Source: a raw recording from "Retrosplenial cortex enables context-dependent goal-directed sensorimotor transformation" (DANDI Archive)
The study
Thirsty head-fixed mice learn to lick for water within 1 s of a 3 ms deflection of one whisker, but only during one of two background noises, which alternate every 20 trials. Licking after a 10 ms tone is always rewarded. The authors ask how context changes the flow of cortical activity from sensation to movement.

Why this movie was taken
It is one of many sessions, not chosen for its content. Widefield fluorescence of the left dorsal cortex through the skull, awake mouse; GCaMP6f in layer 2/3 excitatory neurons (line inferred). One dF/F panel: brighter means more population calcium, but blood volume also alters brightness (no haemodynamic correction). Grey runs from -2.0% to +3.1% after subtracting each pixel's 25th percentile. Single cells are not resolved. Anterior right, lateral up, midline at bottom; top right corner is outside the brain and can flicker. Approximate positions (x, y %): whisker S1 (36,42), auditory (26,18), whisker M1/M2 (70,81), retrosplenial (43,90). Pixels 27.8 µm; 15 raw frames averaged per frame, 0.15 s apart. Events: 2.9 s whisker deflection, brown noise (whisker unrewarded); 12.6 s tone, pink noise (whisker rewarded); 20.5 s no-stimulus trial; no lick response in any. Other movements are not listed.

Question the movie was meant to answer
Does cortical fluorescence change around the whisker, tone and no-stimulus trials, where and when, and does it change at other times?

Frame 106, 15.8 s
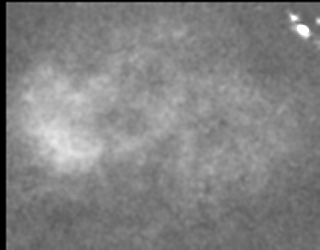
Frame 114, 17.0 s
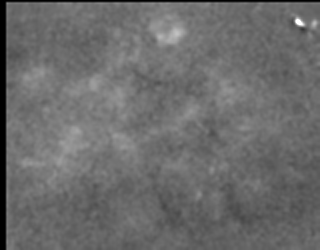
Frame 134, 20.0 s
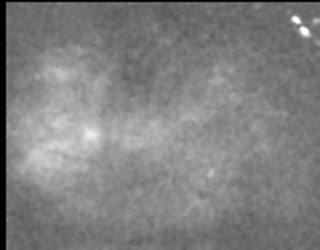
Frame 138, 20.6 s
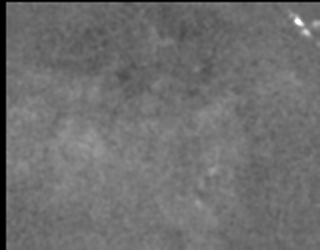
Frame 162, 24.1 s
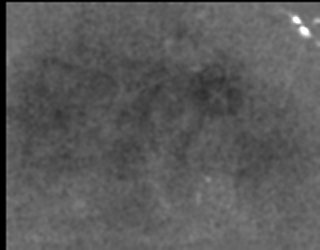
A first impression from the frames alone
The same small cortical focus is recruited in successive posterior bursts. Seen: a compact focus stands out at nearly the same place at 18.5-18.8, 20.0 and 24.8 s, a similar one near 14.0 s, and a weak one at 20.6 s. Its shape is compact while the surrounding burst varies. At 20.1 s it falls before the surrounding cortex. Inference: a local association, rostral visual or trunk population may act as a repeated entry point or hub; fixed optical texture is less likely because it is absent between bursts.

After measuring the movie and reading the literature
One small cortical patch flares repeatedly
In one awake mouse, the same roughly half-millimetre patch of posterior cortex brightened briefly four times in one 30 s clip and again in a second clip of that mouse, but nothing shows that it starts the larger bursts around it.

What came out against the claim first. Blind position clustering does not clearly separate this site from chance, the lead over surrounding cortex does not repeat in the second session, and only 2 of 4 strong events coincide with a detected posterior burst. Full-session statistics, visual maps and body video, which the hub idea needs, are not available.

The spot itself is real. It brightens at frames 95, 124, 134 and 166 by 0.6-1.1% above its surroundings for 0.33-0.72 s, within about 0.2 mm of the same centre, with a weak recurrence at 138. Seven of 11 posterior bursts lack it.

Because the site was chosen after seeing the clip, the fair test is the other clip of the same mouse. After vessel registration, the predicted position is the second most locally variable spot in posterior cortex and shows five events, three clear of motion. Its skew there is ordinary. The map of local variability also repeats between these two clips, even off vessels, but not between mice. I infer one of several fixed domains, in one mouse; nothing wider is claimed.

Could processing or blood produce it? Subtracting each pixel's 25th percentile sets a constant offset and cannot make a transient. Averaging 15 frames and light smoothing blur but do not create a spot; they do hide leads shorter than 0.15 s. Fixed optical gain fails, since similarly bright surroundings give excess from -0.14 to +1.13. Blood remains possible for some events: a vessel branch crosses the site and two main events have a weak vessel-like component locally (-0.31, -0.32). But none resembles the vessel tree outside the focus, where the measure reaches 0.57 at known vessel frames, and the single GFP clip has 2 comparable transients against 38 and 36 in this mouse.

Entry point or hub: not supported. Zero lag dominates, though the site's lag asymmetry is high among sites in this clip. Rise lead is at the 70th and 32nd percentiles, early fall at the 97th and 68th, in the two clips.

Area is inferred. Activity co-varies with more posterior cortex in both clips, favouring rostral visual or parietal cortex, but one of three whisker deflections was accompanied by a rise at the site, so whisker input is not excluded.

The passages of the source paper that I read do not report it. The nearest opened paper, PMC12436497, already shows small RL domains in ongoing activity of pups. What is left is a modest adult example in one mouse.

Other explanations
1. Entry point or hub leading bursts: about 6%. For: in the main clip the disc is slightly ahead of the ring and falls earlier; its lag asymmetry against the ring is at the 99th percentile of sites, 89th against posterior cortex. Against: lag 0 dominates (0.82 v 0.11); rise lead is at the 70th percentile here and 32nd in the second session; in the second session events barely involve wider posterior cortex (average disc 0.95, posterior 0.06). Leads under 0.15 s cannot be tested here. 
2. Blood vessel or movement: about 9%. For: a small vessel branch crosses the site; within 14 px the event image correlates negatively with the vessel map at 124 and 166 (-0.31, -0.32) and at second-session frame 78 (-0.58), as constriction might give; second-session frame 85 resembles the vessel tree off-site (0.40); bright vessels are visible around second-session frame 9. Against: at the four main events off-site correlation is -0.09 to 0.04, while the same measure finds 0.47-0.57 at known vessel frames; the spot is a disc; 2 transients >=0.5% over 132 sites in GFP v 38 and 36 in this mouse. One GFP clip only. 
3. Fixed optical gain or texture: about 4%. For: excess correlates with ring (0.46, 0.58). Against: with ring signal 1.5-1.7% the excess is -0.14 (frame 107) or +1.13 (frame 134). 
4. Chance overlap among many foci: about 7%. For: hundreds of foci and blind clustering at the null. Against: predicted-site test in the second session.

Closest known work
Nearest: PMC12436497 (opened by keyword): widefield calcium imaging shows small visually driven spots around V1, RL split in two, and matching correlated spots in ongoing activity of P10-11 pups. Same: small domains near this location in ongoing activity. Differs: visual mapping in adults, ongoing activity only in pups. Left as new: one fixed patch flaring singly in an adult during a task, in one mouse. 
PMC7026117 (opened by keyword): reproducible spontaneous 'sensory motifs' in mouse limb and barrel S1. Same: recurrent regional events. Differs: voltage dye, other areas, stress question. 
PMC11136495 (opened by keyword): spontaneous heterogeneous ensembles at cell resolution; no fixed focal site in the passages read. 
PMC13537763 (not opened, abstract only): localised functions in and around medial parietal cortex; cell-level task tuning.

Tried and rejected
First peak detector was flooded by the black left border, so it was padded. A first saturation filter discarded two movies; rerun with a posterior-only filter. Blind clustering did not clearly single out the site. An apparent lead in the event-triggered average is biased by alignment on peak excess and was not upheld against other sites and the second session. The whisker-response test was inconclusive. Not possible here: full-session event statistics, retinotopy, body video, two-photon, raw frame rate.

